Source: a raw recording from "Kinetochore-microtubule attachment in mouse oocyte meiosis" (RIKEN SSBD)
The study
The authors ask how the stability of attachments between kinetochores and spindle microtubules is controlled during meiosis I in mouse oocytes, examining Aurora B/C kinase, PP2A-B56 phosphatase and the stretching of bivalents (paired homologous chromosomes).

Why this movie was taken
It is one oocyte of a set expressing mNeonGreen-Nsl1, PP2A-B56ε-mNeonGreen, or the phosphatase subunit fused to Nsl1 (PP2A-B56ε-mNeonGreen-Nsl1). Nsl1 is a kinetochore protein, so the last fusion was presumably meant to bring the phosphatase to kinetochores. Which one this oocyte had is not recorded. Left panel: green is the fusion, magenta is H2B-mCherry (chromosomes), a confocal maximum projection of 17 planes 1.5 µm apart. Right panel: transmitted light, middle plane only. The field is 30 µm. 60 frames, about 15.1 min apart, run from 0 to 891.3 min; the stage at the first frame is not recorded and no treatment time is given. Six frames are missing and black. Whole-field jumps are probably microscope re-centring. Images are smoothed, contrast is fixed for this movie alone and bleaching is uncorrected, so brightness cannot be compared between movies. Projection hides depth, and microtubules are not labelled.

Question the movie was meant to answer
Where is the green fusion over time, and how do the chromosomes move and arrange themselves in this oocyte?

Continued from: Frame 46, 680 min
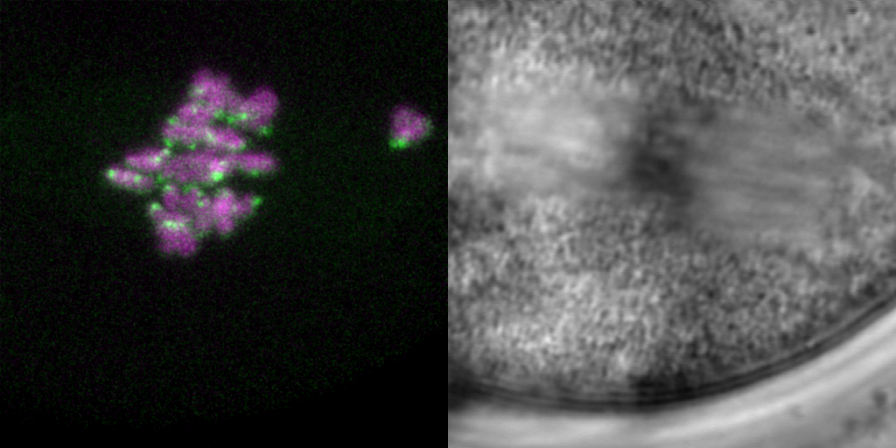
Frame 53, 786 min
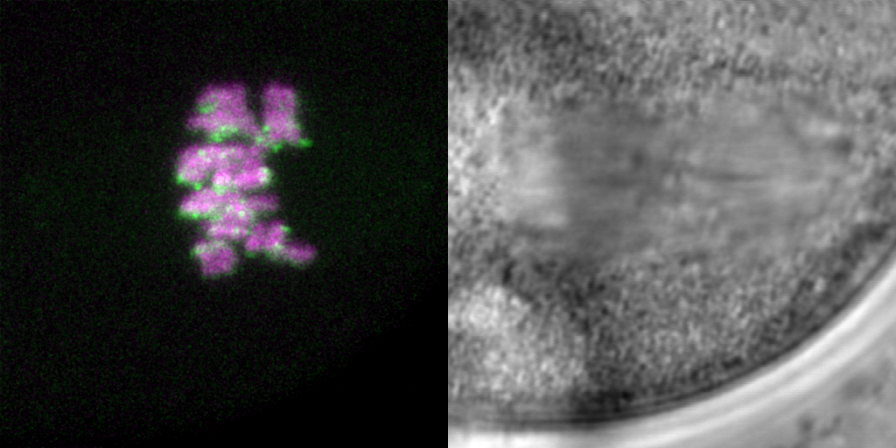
The oocyte has brought its last stranded chromosome back to the second meiotic spindle's middle and formed a near-complete plate. This chromosome's distance from the group's centre falls from about 14 to 11 µm by 695 min and 9 µm by 725 min, and by 740 min it has merged with chromosomes protruding on that side. At 725 min its fusion foci lie on opposite sides, so sister kinetochores may have begun engaging both poles, though it could also have turned.

The group narrows along the spindle from about 11 to 6–7 µm through most of its width, midway along the striated zone. Two chromosomes still protrude, one with arms pointing outward, and foci remain mixed through the plate, so uniform biorientation is unproven.

The fusion now covers whole chromosomes, with arms at about half the brightness of the kinetochore foci. A blurred chromatin mass, probably the polar body's, appears at 695 min with no measurable fusion signal, so the coating is specific to chromosomes in the oocyte. That mass and a cell boundary visible again by 786 min support the polar body's separation.

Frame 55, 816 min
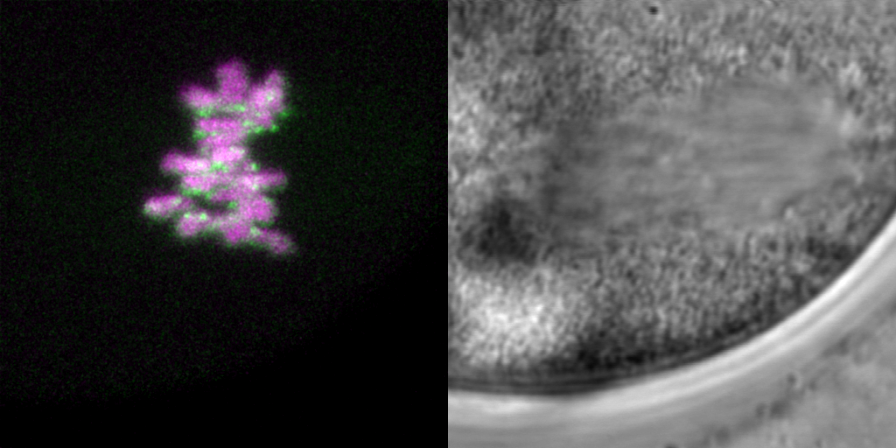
The oocyte is holding its chromosomes near the middle of the second meiotic spindle without tightening the plate or entering anaphase. The plate stays about 13 µm across, but its end nearer the polar body boundary loosens: one chromosome works outward on one side by 801 min and farther by 816 min, while another keeps protruding on the opposite side, so the set there now spans roughly 10 µm along the spindle. Ongoing loss and correction of attachments could produce this back-and-forth, although a slight spindle turn would also change the outline.

Many chromosomes now turn their arms outward from fusion foci lying within the plate, most clearly in the fan at the far end. Polar ejection forces on arms, while kinetochores stay near the spindle's middle, would fit. Foci still do not form two facing rows, so general sister biorientation remains unproven.

Striations still converge toward the cortex-side end, suggesting a stable spindle. The fusion keeps coating the arms at about half the brightness of the kinetochore foci, with no midzone band.

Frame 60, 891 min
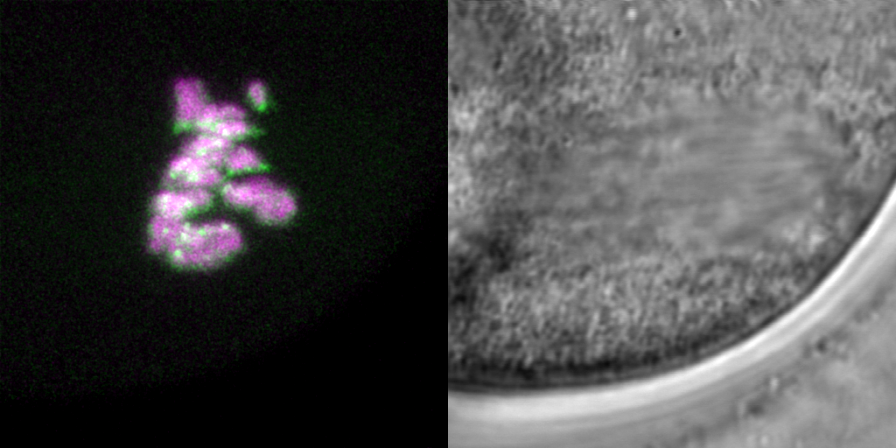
The oocyte remains held at a dynamic, metaphase II-like stage, with individual chromosomes repeatedly leaving the plate and rejoining it. The chromosome protruding toward the cortex-side pole detaches by 846 min, lying about 5 µm from the plate's middle along the spindle, and has probably rejoined by 861 min. A small chromosome then sits apart at the plate's far end and is no longer separate by 876 min. By 891 min a similarly small one lies beyond that end and a cluster bulges toward the cortex-side pole, so the plate ends loose, still about 13 µm across.

The first and last outliers keep their brightest fusion signal toward the plate, arms outward, so weak attachment plus polar ejection fits better than poleward pulling. The small outliers project to about 2–3 µm², against about 5 µm² for the first, so they could be single chromatids, which cannot easily biorient, but a tilted chromosome would look similar. The split near the polar body end at 861 min does not progress, so it is not anaphase. Mature mouse oocytes normally arrest at metaphase II until fertilised. The fusion now outlines whole chromosomes, arms at about half the brightness of the foci, with no midzone band.

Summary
This mouse oocyte leaves prophase arrest and segregates its chromosomes in the usual sequence, but untidily. Its nucleus breaks down between 15 and 30 min. By 106 min, condensed bivalents lie scattered with kinetochore foci mostly inward and arms outward, probably pushed over a microtubule ball. From about 242 min, homologous kinetochores are pulled apart along a shared axis while chiasmata resist, and bivalents gather into a loose band. Anaphase I is evident by 347 min, with a lagging chromosome and no tight plate beforehand. Cytokinesis follows, and the midzone compacts, probably into a midbody, then disperses by about 499 min. The retained chromosomes stay condensed, scatter from 438 min as a new array probably forms, and apparently take in chromosomes left near the division site by 574 min. A striated, bipolar-looking spindle then gathers them; the last distant outlier joins by 740 min. Meanwhile the fusion spreads from kinetochores over the chromosome arms. The oocyte ends at 891 min held at a metaphase II-like stage, with single chromosomes leaving and rejoining a loose plate.

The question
The movie answers this in outline. The fusion marks kinetochore foci in both stages (106–332 and 438–891 min). At 347–363 min it concentrates at the presumed midzone while kinetochore foci dim to about a third; it becomes a plug by 393 min and is nearly gone there by 499 min. From about 529–574 min it also coats the arms of the oocyte's chromosomes, reaching about half of focus brightness by 695–891 min, while polar body chromatin stays almost unlabelled. Chromosomes are scattered (106–211 min), loosely banded (302–332 min), separated (347–363 min), scattered again (453–574 min), then in a near-complete plate (755–891 min). Attachment stability is not shown, because microtubules are unlabelled and projection hides depth. The construct is unrecorded. Of three sibling oocytes, one shares the midzone signal, the arm coat and the early anaphase; the other two show no arm coat and divide later, and one of them shows no midzone band. This suggests, without proving, that this oocyte carries a phosphatase-containing fusion.

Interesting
First, the fusion moves to the midzone at anaphase I and onto chromosome arms in meiosis II. PP2A-B56 acts with KIF4A at the mitotic central spindle (PMC7108865) and binds RepoMan on chromatin under Cdk1 control (PMC4703885), so partner-driven recruitment could explain both. I am confident of both accumulations, less of the cause. Imaging the known constructs side by side, with a B56 mutant unable to bind its partner motif, would test it.

Second, anaphase I begins 5–5.5 h after nuclear breakdown, with unaligned bivalents, against roughly 6.5–7 h in two siblings. Attachments may have satisfied the checkpoint too early, or been stabilised without correction. The misalignment is clear; the cause is a guess from four oocytes. Mad2 imaging, cold-stable microtubule assays and matched controls would help.

Third, chromosomes near the division site appear to rejoin the oocyte's array (529–619 min), and outliers about half the usual size at 861–891 min could be single chromatids. The egg might therefore be aneuploid. I am moderately sure of the first and unsure of the second, given projection and re-centring. Membrane labelling with full z-stacks, then kinetochore counts in monastrol-treated eggs, would test both.

